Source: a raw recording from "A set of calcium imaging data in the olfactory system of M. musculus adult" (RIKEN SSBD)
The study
In vivo two-photon GCaMP imaging (Olympus FV1000) of the adult mouse olfactory system, from sensory neurons to mitral/tufted cells. The collection was made to compare activity during nasal airflow (natural breathing, artificial sniffing or continuous flow) and during odors at several dilutions.

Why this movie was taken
It is one trial of many, with octylamine 1:100 under continuous airflow in place of sniff pulses; a companion trial used periodic airflow (one artificial sniff per 0.6 s). The odor itself may be pulsed. The signal is thought to come from mitral/tufted dendrites in glomeruli (inferred); the GCaMP variant is not recorded. Both panels show the same 509 x 24 µm strip, 0.66 µm per pixel (enlarged 3x). Top, gray: fluorescence, lightly smoothed. Bottom: dF/F against the mean of 47-52 s, 4 µm blur: black no change, red +30%, yellow +80%, white +150% or more, blue -25%, cyan -50%. 207 frames, 0.106 s apart, each the mean of 3 scans, cover 47.0-68.8 s of a 76 s recording. Odor times are not recorded; onset near 54 s is only inferred from other sampled trials, and offset is unknown. No motion or bleaching correction; detector offset not subtracted.

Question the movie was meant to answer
Does calcium signal along the strip change around odor delivery under continuous airflow and, if so, where, when and in which direction?

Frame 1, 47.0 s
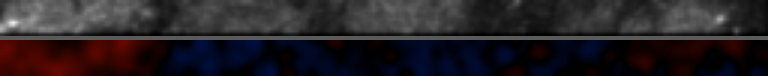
The strip probably crosses a row of glomeruli in the olfactory bulb, since its brighter patches, the clearest about 100 µm wide, are separated by darker gaps. Each glomerulus gathers axons from sensory neurons expressing one receptor type. The axons release glutamate onto the dendritic tufts of mitral and tufted cells, while periglomerular and other interneurons restrain both. If, as inferred, GCaMP is in those tufts, it reports calcium entering with spikes and synaptic input, more slowly than the spikes themselves. Normally each sniff delivers odor and an airflow stimulus together, so glomerular input is rhythmic. Continuous flow removes that imposed rhythm, and the trial asks which glomeruli octylamine excites or suppresses without it.

Odor is probably still about 7 s away, and one glomerulus may be faintly active. The end glomerulus with the brightest resting fluorescence is about 8% above its own baseline mean across nearly its whole width, whereas the next two sit 2-3% below theirs. A small rise filling one patch and stopping at its border fits tufts sharing weak synchronous input, but one frame cannot show whether it is a burst or part of a continuing fluctuation. The weak mottling elsewhere is within noise.

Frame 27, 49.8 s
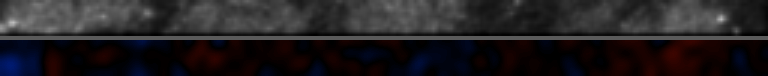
The end glomerulus keeps fluctuating by a few percent, so its start-of-movie rise was one of several brief swings rather than a single long burst. Calcium reaches about 7-8% above its mean at 47.0, 47.4 and 48.1 s and about 4% at 48.9 and 49.4 s, and falls to 5-7% below it in between. Its two halves move together while its neighbours do not share the swings, which fits weak, intermittent drive to one set of tufts. Sensory axons are a plausible source: in the periodic-airflow companion trials this glomerulus follows each airflow pulse strongly, and in other work even unpatterned airflow activates sensory axons in about half of glomeruli (PMC13116878). Residual airflow drive is therefore a good guess, though the movie does not record it.

The bright spot at the extreme end brightens and dims with the rest of this glomerulus, so calcium explains it at least as well as a focus change. The glomeruli toward the other end vary by no more than about 2-5%, too little and too brief to read as separate events.

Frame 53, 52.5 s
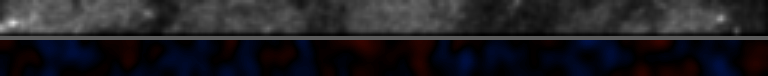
The strip stays at rest, apart from the same small, brief calcium swings in the end glomerulus. It rises to about 9% above its mean at 50.4 s, 7% at 51.0 s and 6% at 52.2-52.4 s, with dips of 3-4% between them, so its weak excitation recurs. These swings are about twice as large as those of its neighbour and fill the glomerulus, as expected if one receptor type still receives some drive under steady flow. Their spacing is near 0.6 s at times but too weak and irregular to call a rhythm, and no other glomerulus shares it.

The neighbour's slight dip at 50.2 s is only about 4% and lasts a frame or two, and the glomeruli toward the other end waver by a few percent around their means. By 52.5 s, just past the baseline window, every glomerulus is within about 2% of its mean, so bleaching or drift is small so far. There is no sign yet of an odor response.

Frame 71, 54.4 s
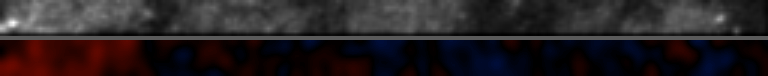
The end glomerulus has just risen again, to about 8% above its mean at 54.4 s, while the others stay within a few percent of baseline. This fits weak shared drive onto one set of tufts. It comes near the inferred odor onset, but its size matches the swings this glomerulus has shown since 47 s, so it could be another of them or the first step of an octylamine response. Only persistence or growth would favor odor.

The lead-up shows the same restlessness. The glomerulus reaches about 5% above its mean at 53.5 s, falls to about 5% below it at 53.8-53.9 s, and is back at its mean by 54.1 s. The tissue shows no clear displacement, and the bright spot at the extreme end changes with the rest of the glomerulus, so a focus shift is not needed to explain such small swings. The remaining glomeruli show no consistent excitation or suppression.

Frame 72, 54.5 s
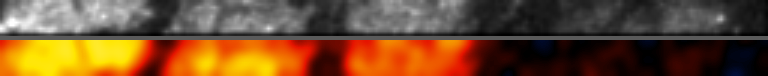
Three neighbouring glomeruli are now strongly excited, very probably by octylamine reaching the nose. In about 0.1 s, calcium jumps to roughly 70-90% above baseline in the brightest end glomerulus, 50-80% in its neighbour and 40-60% in the third. Each rise fills its glomerulus, while the gaps between them change far less. Focus shift cannot easily explain such large gains without matching losses.

This suggests that sensory axons of at least three receptor types fire almost together, driving a synchronous spike volley in the mitral/tufted tufts. In other work, gap junctions between apical tufts couple mitral cells within a glomerulus (PMC3459005), which would help them respond as a unit. Steady airflow evidently does not prevent a sharp onset, although a valve-linked pressure change could contribute.

The glomeruli toward the other end are still near baseline, so the first input is selective, with no clear suppression. The end glomerulus's rise at 54.4 s could have been the leading edge of this response, but it was no larger than its earlier spontaneous swings.

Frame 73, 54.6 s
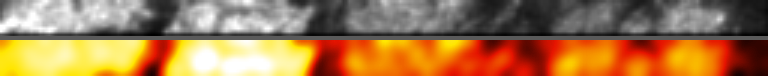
The odor response has spread to the glomeruli toward the other end, so nearly the whole strip is now excited. Those tufts were near baseline at 54.5 s and stand about 40-70% above it one frame later, so the input is staggered across glomeruli. The delay of about 0.1 s probably reflects receptor types with slower or less sensitive octylamine responses, or later odor arrival at their sensory neurons; in other work, glutamate onset in mitral/tufted dendrites varies among glomeruli by a similar amount (PMC8059884). A strong 1:100 stimulus would be expected to recruit many types, though a pressure change at the valve could still contribute.

The second glomerulus has overtaken the end one, at roughly 100-150% against 90-120%, while the third has gained little. Tufts thus differ in gain as well as timing; early feedback inhibition might restrain the third, but this is a guess. The dim zone beyond the third also rises, perhaps through out-of-focus dendrites, whereas the gaps among the first three stay low. No suppression is visible.

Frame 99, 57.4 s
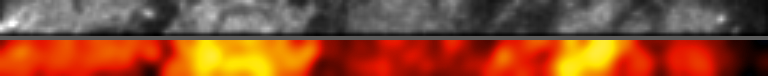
The odor response is a train of separate volleys, one about every 0.6 s from the onset onward, so the tufts are not following one steady input. The end glomerulus peaks at 54.7, 55.3, 55.9, 56.5 and 57.1 s, at about 105% above baseline at first and 88% by the fifth volley, and empties to 20-30% after each. Its neighbour peaks in step, declining from about 140% to 120%, with troughs near 45-60%. Both therefore keep most of their response from volley to volley.

Toward the other end, the strong glomerulus rises just as fast but peaks about 0.1 s later, near 140% on the first two volleys and 105% on the fifth. The patch beyond it adapts far more, from about 125% to 45%. The third is different again: it reaches about 55% once at onset, then stays near 15-30%, dipping briefly when its neighbours peak. Receptor adaptation, falling glutamate release or feedback from periglomerular and short-axon cells could each set these different time courses. In other work, glutamate input itself facilitates or adapts differently among glomeruli (PMC8059884), so inhibition is not required.

Odor pulses, residual airflow pulsation, breathing or a bulbar circuit rhythm could supply the beat. No glomerulus falls below baseline.

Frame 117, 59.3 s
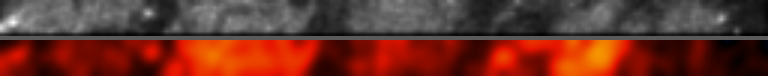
The first two glomeruli remain driven at the same beat, one cycle per 0.6 s since odor onset. The end glomerulus swings between roughly 86-92% above baseline (57.7, 58.3 and 58.9 s) and 14-22% (57.5, 58.1, 58.7 and 59.3 s), and its neighbour between about 116-120% and 38-44%. The fall at 59.3 s is thus a trough, not odor offset. The pace equals the companion trial's 0.6 s sniff, and a repeat of this continuous-flow trial has the same period starting at the same delay from its own onset. That favors machine-timed odor pulses, or pressure pulses accompanying them, over breathing.

Peaks hold while troughs are only slightly deeper than in the preceding seconds, so each volley still delivers strong input and the tufts clear most of their calcium before the next.

The strong glomerulus toward the other end peaks about 0.1 s after the first two and stays above about 40%. The third stays near 20% and dips to about 10% for 0.1-0.2 s just after its neighbours peak, suggesting delayed input or lateral inhibition. The tissue shifts by no more than about 1 µm over the cycle, so movement is an unlikely cause of the large swings, and the dip is too small to exclude it there.

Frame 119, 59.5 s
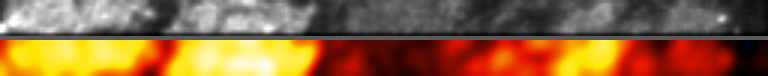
The first two glomeruli have received another synchronous volley, confirming that 59.3 s was a trough and odor drive continues. In about 0.2 s, calcium in the end glomerulus climbs from about 15% to nearly 90% above baseline, and in its neighbour from about 40% to 110%. The rise comes on schedule for the 0.6 s rhythm and fills each glomerulus while the gap between them stays low, as expected if many sensory axons drive the shared tufts together.

The strong glomerulus toward the other end barely changes at 59.4 s, then rises to about 80%, while the patch beyond it reaches only about 20-30%. This lag of about 0.1 s repeats the order at odor onset, so it probably reflects consistent differences in odor access, receptor kinetics or circuit delay.

The third glomerulus again does not join in, slipping from about 19% to 13% as its neighbours rise. Lateral inhibition could contribute, but so could decay of its own, differently phased input; it is not suppressed below rest.

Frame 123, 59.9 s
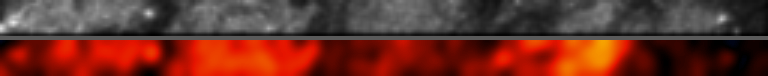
The tufts have completed another 0.6 s cycle and let most of their calcium fall again, so odor drive is arriving as separate volleys. The end glomerulus holds about 85-90% above baseline through 59.6 s, then drops to 20-30% by 59.8-59.9 s. Its neighbour falls to about 35%, slightly lower than its last trough.

The strong glomerulus toward the other end peaks later, near 100% at 59.6-59.7 s, and still holds about 50%. Its lag therefore covers the fall as well as the rise, suggesting later or longer input. The patch beyond it returns almost to baseline.

The third glomerulus comes close to baseline at 59.6 s, then brightens to about 20% at 59.8 s as the others decline, before easing to 15%. Release from lateral inhibition or delayed input could explain this. The end glomerulus sheds two thirds of its signal in 0.2 s, which requires a fairly fast indicator and an abrupt stop in spiking; no matching displacement of the tissue accompanies it.

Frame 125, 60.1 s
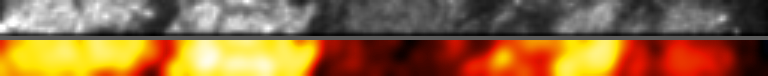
The tufts have received the next volley on schedule, the tenth since onset, so rhythmic drive persists some 5-6 s into the response. The first two glomeruli make most of their climb within 0.1 s and then add less: the end one goes from about 22% to 71% and then 87% above baseline, and its neighbour from about 34% to 83% and then 110%. So brief a rise suggests that many sensory axons fire together. Their peaks are only about a fifth below the first volley's, whereas the patch at the far end has lost about 70% of its initial peak, so adaptation is specific to the glomerulus.

The strong glomerulus toward the other end gains less at 60.0 s, then reaches about 95%. The patch beyond it follows to about 30%, so the roughly 0.1 s lag holds again and probably reflects a stable difference in input or circuit timing.

The third glomerulus stays low while its neighbours are excited, at about 17% at 60.0 s and 11% at 60.1 s, above rest. Lateral inhibition fits, but so do decay and differently timed input.

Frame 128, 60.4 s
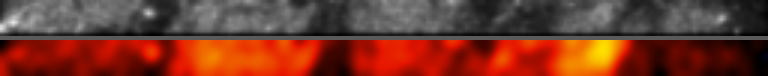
The tufts have passed their peak and emptied again, closing another 0.6 s cycle, so each volley still ends before the next begins. The first two glomeruli hold high calcium to 60.2 s. By 60.4 s the end one has dropped from about 75-85% to below 20% above baseline, and its neighbour from 105-110% to about 40%. The strong glomerulus toward the other end peaks at 60.2 s and still holds about 60%, keeping its lag. The patch beyond peaks with it, but falls to about 10%, so late input alone does not mean slow decay.

The third glomerulus reaches its low of about 7% at 60.2 s, then gains nearly 20% across its width in 0.2 s as the others decline, to about 25%. Decay can explain its earlier fall but not this rise, which needs delayed drive or release from inhibition. In other work, suppressed mitral/tufted calcium is nearly always matched by reduced glutamate (PMC8059884), so a brief gap in its own sensory input is as plausible as inhibition from neighbours.

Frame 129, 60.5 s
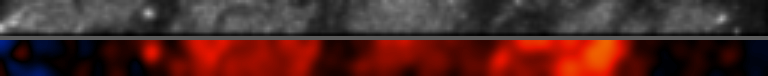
The tufts have reached the trough due in the 0.6 s cycle, but it is deeper than the last one, so almost no fresh input seems to be sustaining calcium just now. The end glomerulus loses its remaining 18% or so and sits at baseline, whereas it held 20-30% in the trough at 59.8-59.9 s. Its neighbour drops to about 20%, and the strong glomerulus toward the other end to about 37%, still the slowest to empty.

The third glomerulus falls from about 25% to 15% with the others, instead of rising as they decline. That weakens release from lateral inhibition as the whole explanation of its swings, and fits brief, differently timed input better. A focus shift is a poor explanation, since the tissue keeps its position and each glomerulus falls by a different amount.

Small patches in the end glomerulus lie slightly below baseline, too weak and broken up to call suppression. Odor drive may be waning, but only a weak or missing volley at about 60.6-60.7 s would support that.

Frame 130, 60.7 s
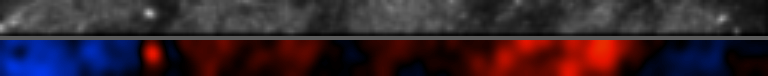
The volley due at 60.6-60.7 s has not arrived, so the odor-driven excitation has probably stopped, after ten volleys in about 6 s. Instead of climbing to about 85%, the end glomerulus falls from baseline to roughly 13% below it across nearly its whole width. This is the first clear, glomerulus-wide drop below rest in the response, and about twice the depth of its swings before odor. Its neighbour and the third fall to about 3-7%, and the strong glomerulus toward the other end to about 25%, still the slowest to empty. The patch beyond it dips slightly below baseline.

Losing odor input explains the return to rest, but a dip below it needs tufts to lose tonic or spontaneous drive too, perhaps through lingering interneuron inhibition or quieter sensory axons after odor. The small pre-odor swings of this glomerulus cannot have raised its baseline enough to account for the drop. The bright spot beside it stays sharp and above its own baseline, a separate element that is losing calcium more slowly. One missed beat makes offset likely; a second would strengthen the case.

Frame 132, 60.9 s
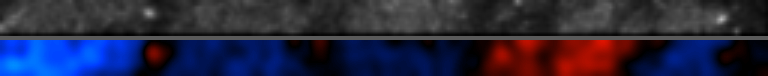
Tufts in most glomeruli now sit below their resting calcium, and no late volley has arrived to refill them. The end glomerulus deepens from about 13% to 26% below baseline. Its neighbour and the third cross from slightly above baseline to roughly 5-8% below within 0.2 s. The patch beyond the strong glomerulus also sinks, to about 10% below.

Loss of odor drive plus silenced spontaneous or airflow-driven firing would fit, whether sensory axons fall quiet or interneurons keep inhibiting. In other work, sensory-neuron firing, including that evoked by airflow, sets much of a glomerulus's resting calcium (PMC13116878). In the periodic-airflow companion trials this same glomerulus dips after odor and nearly loses its airflow rhythm while it does, which supports missing drive. Bleaching is too slow for the drop, and a chance focus shift would not recur in every trial.

The strong glomerulus is still about 20% above baseline, so the dimming is not uniform. The next beat, due near 61.2 s, will test offset.

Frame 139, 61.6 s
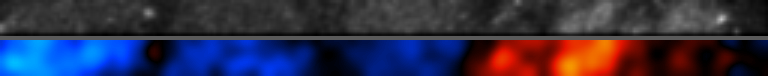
The two ends of the strip have parted: tufts in the first three glomeruli stay below resting calcium, while those toward the other end are excited again. The beat due near 61.2 s fails in the first two, as offset predicts. The end glomerulus deepens to about 31-33% below baseline, its neighbour to 15-16% and the third to 11-13%, mostly by 61.2 s, then levels off. Such sustained, glomerulus-wide loss suggests tonic drive is being withheld, by inhibition or quieter sensory axons.

The strong glomerulus, at its lowest near 16% at 60.8 s, turns upward: it holds about 28% at 61.0-61.2 s and reaches 40-45% by 61.4-61.6 s. The patch beyond it rises from about 11% below baseline to 6-9% above. The same two glomeruli rise after odor in the repeat trial, so a post-odor response, or odor lingering at their sensory neurons, is more likely than chance spontaneous input. The climb is too gradual for an ordinary volley. Inhibition between glomeruli is possible, but the dip began before this rise.

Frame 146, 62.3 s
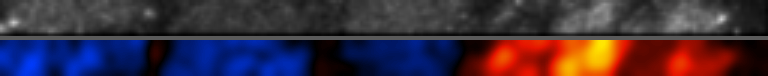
The tufts toward the other end keep gaining calcium while the end glomerulus starts to recover from its dip. The strong glomerulus ramps from about 45% above baseline to 60% by 62.2-62.3 s, and the patch beyond it, back near baseline at 61.8 s, reaches about 20%. The climb is uneven but has no 0.6 s emptying, so leftover odor volleys are unlikely. Slow sensory input, lingering odor or a post-odor response in the bulb would fit.

Over the last 0.3 s the end glomerulus goes from about 28% to 14% below baseline, probably as tonic drive returns. Because both ends rise together, my suggestion of inhibition between glomeruli looks weaker. A bright spot reappears at the extreme end around 62.2 s. It also dims and returns with this glomerulus's dip in the other trials, so it probably belongs to the same calcium change rather than to refocusing. The second stays about 13% low and the third about 8%, so the recovery is mainly local.

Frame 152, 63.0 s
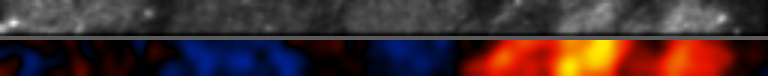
The end glomerulus has returned to its resting calcium level, probably because tonic or spontaneous drive to its tufts has resumed about 2 s after the odor rhythm stopped. It climbs from about 14% below baseline at 62.3 s to baseline by 62.9 s, patchily but across its width, then holds. The return also shows that bleaching did not cause this dip.

The second and third glomeruli are still about 8% and 5% low but easing, so suppression lifts glomerulus by glomerulus, earliest where it had been deepest.

The strong glomerulus toward the other end holds about 60-70%, with only a slight sag near 62.7 s. Without a real trough for over 0.6 s, leftover rhythmic volleys look less likely than sustained local input or a prolonged off-response. The patch beyond it gains from about 22% to 34%.

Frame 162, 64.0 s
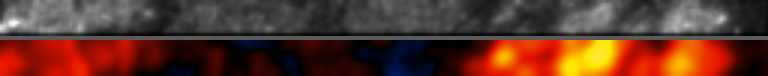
The end glomerulus has gone from rest to renewed excitation. Its tufts hover near baseline until 63.6 s, reach about 6-9% by 63.7-63.8 s, then 16-22% at 63.9-64.0 s. The rise stops near the glomerulus's border and its bright spots stay sharp, so shared local input explains it better than refocusing. It already exceeds any of this glomerulus's swings before odor. Because the repeat trial shows a similar climb at about this time after odor, rebound from suppression or a delayed post-odor response is more likely than chance spontaneous activity. A single step cannot show whether a rhythm is returning.

The second and third glomeruli lose most of their dip, drifting to within a few percent of baseline, with a patch of the third still slightly low. This weakens slow drift as the cause and supports fading suppression.

The strong glomerulus toward the other end holds about 70-75% without a trough, and the patch beyond creeps to about 45%. Such steadiness favours sustained local input or a prolonged off-response over separate volleys.

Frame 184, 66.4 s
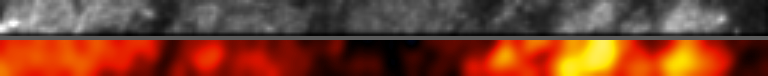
Calcium is building slowly along the strip without separate volleys, which suggests sustained or asynchronous drive to the tufts. The end glomerulus holds about 20-30% above baseline, sags to about 18% at 64.9 s, then climbs to roughly 33% by 65.1 s and 35-40% from 65.6 s on. It has now been raised for over 2 s, so post-inhibitory rebound, lingering odor or a prolonged off-response would all fit. In other work, glutamate input to some glomeruli rises slowly or outlasts the odor (PMC8059884).

The second glomerulus follows later: near baseline until 64.6 s, it reaches about 9-18% from 64.8 s and 22% at 66.4 s, with one patch near 30%. That patch also becomes more distinct in raw fluorescence, so local dendritic activity is likely, though a slow focus change could contribute. The third only regains baseline, ending at most about 5% above it.

The strong glomerulus holds about 75-80%, while the patch beyond creeps from about 45% to 55%. No 0.6 s swings return.

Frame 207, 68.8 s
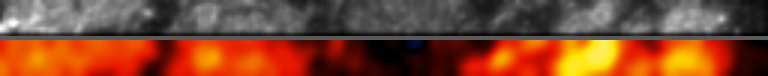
The tufts have settled into a sustained, glomerulus-specific excitation some 8 s after the odor rhythm stopped. The strong glomerulus holds about 75-83% above baseline, the patch beyond it about 50-60% and the end glomerulus about 40-49%, with only small fluctuations and no 0.6 s emptying. Such plateaus need continuing calcium entry, probably from asynchronous sensory input or persistent local excitation.

Only the second glomerulus clearly keeps gaining. It creeps from about 22% to 28-30% by 68.3 s, then reaches about 39% across much of its width at 68.8 s, with its patch near 50%. This spread weakens my suggestion of activity confined to one dendritic patch. The third stays within about 8% of baseline, so uniform brightening or drift is unlikely.

Overall, this trial shows ten rhythmic volleys after the inferred odor onset, transient suppression in some glomeruli, then uneven late excitation. The repeat trial has the same sequence in the same glomeruli, so the late phase is linked to the trial's stimulus and not to chance spontaneous drive. Without odor times or an odor-free control, lingering odor and a circuit off-response cannot be separated.

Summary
In glomeruli, sensory axons excite mitral/tufted tufts while interneurons restrain them. Here inferred tuft calcium stayed near rest from 47 to 54 s, apart from brief swings of up to about 9% in the end glomerulus. At 54.5 s three neighboring glomeruli brightened sharply; by 54.6 s nearly the whole strip was excited, and first-volley peaks reached about 105-140% above baseline in all but the third. The response was a train of ten volleys, one every 0.6 s from 54.7 to 60.1 s. The first two glomeruli kept about 80% of their peak, while the patch at the far end lost about 70%. The distant glomeruli lagged by about 0.1 s, and the third, after one onset peak of about 55%, stayed near 20% and dipped when its neighbors peaked. The volley due at 60.6-60.7 s failed. The first three fell below rest, the end one by about 33%, while the strong distant glomerulus, never below rest, climbed again from 60.8 s. The end glomerulus recovered by 62.9 s, and by 68.8 s all but the third held slow, sustained calcium elevation.

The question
Yes for the calcium, only partly for its cause. Calcium clearly changes under nominally continuous airflow: 54.5-54.6 s shows glomerulus-wide increases across most of the strip, repeated every 0.6 s until 60.4 s, and 60.7-62.3 s shows decreases in the first three glomeruli. From 61 s at the far end and 64 s at the near end, calcium rises again. The direction therefore depends on place and time. A repeat continuous-flow trial shows the same sequence in the same glomeruli, which argues against chance spontaneous activity. Odor times are unrecorded and there is no odor-free control, so attribution to octylamine remains an inference. The 0.6 s rhythm also questions whether odor input was truly steady. Tissue displacement stays near 1 µm and cannot produce these opposite, glomerulus-specific changes; a small focus contribution cannot be excluded.

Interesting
1. The 0.6 s rhythm starts with the first volley and ends with the last. In the repeat trial its period is identical and its phase shifts together with the later onset, and the end glomerulus, which follows airflow pulses strongly in the periodic trials, shows almost no such beat outside the response. Machine-timed odor pulses are the likeliest source; pressure pulses that accompany them remain possible, and breathing is unlikely. The rhythm is certain, its source is not. Record valve, pressure and respiration signals, and compare odor-free trials.

2. The third glomerulus dips as its neighbors peak and recovers as they empty, in the repeat trial too, yet all dim together at 60.5 s. This could be differently timed receptor input or lateral inhibition; other work finds suppressed mitral/tufted calcium nearly always matched by reduced glutamate (PMC8059884), which favors the first. Confidence is low to moderate. Average across cycles, image sensory axons or glutamate separately, and silence short-axon or periglomerular cells.

3. Suppression ends glomerulus by glomerulus and gives way to uneven plateaus. In the periodic-airflow trials the end glomerulus nearly loses its airflow rhythm during the same dip, so drive to its tufts is missing or blocked; there its late plateau is also near zero, against about 30-45% under continuous flow. Quiet sensory axons, interneuron inhibition followed by rebound, or lingering odor are possible. I am fairly sure of the sequence, unsure of the cause. Repeat trials with blanks and longer recordings, and compare axonal with tuft calcium under GABA receptor blockade.

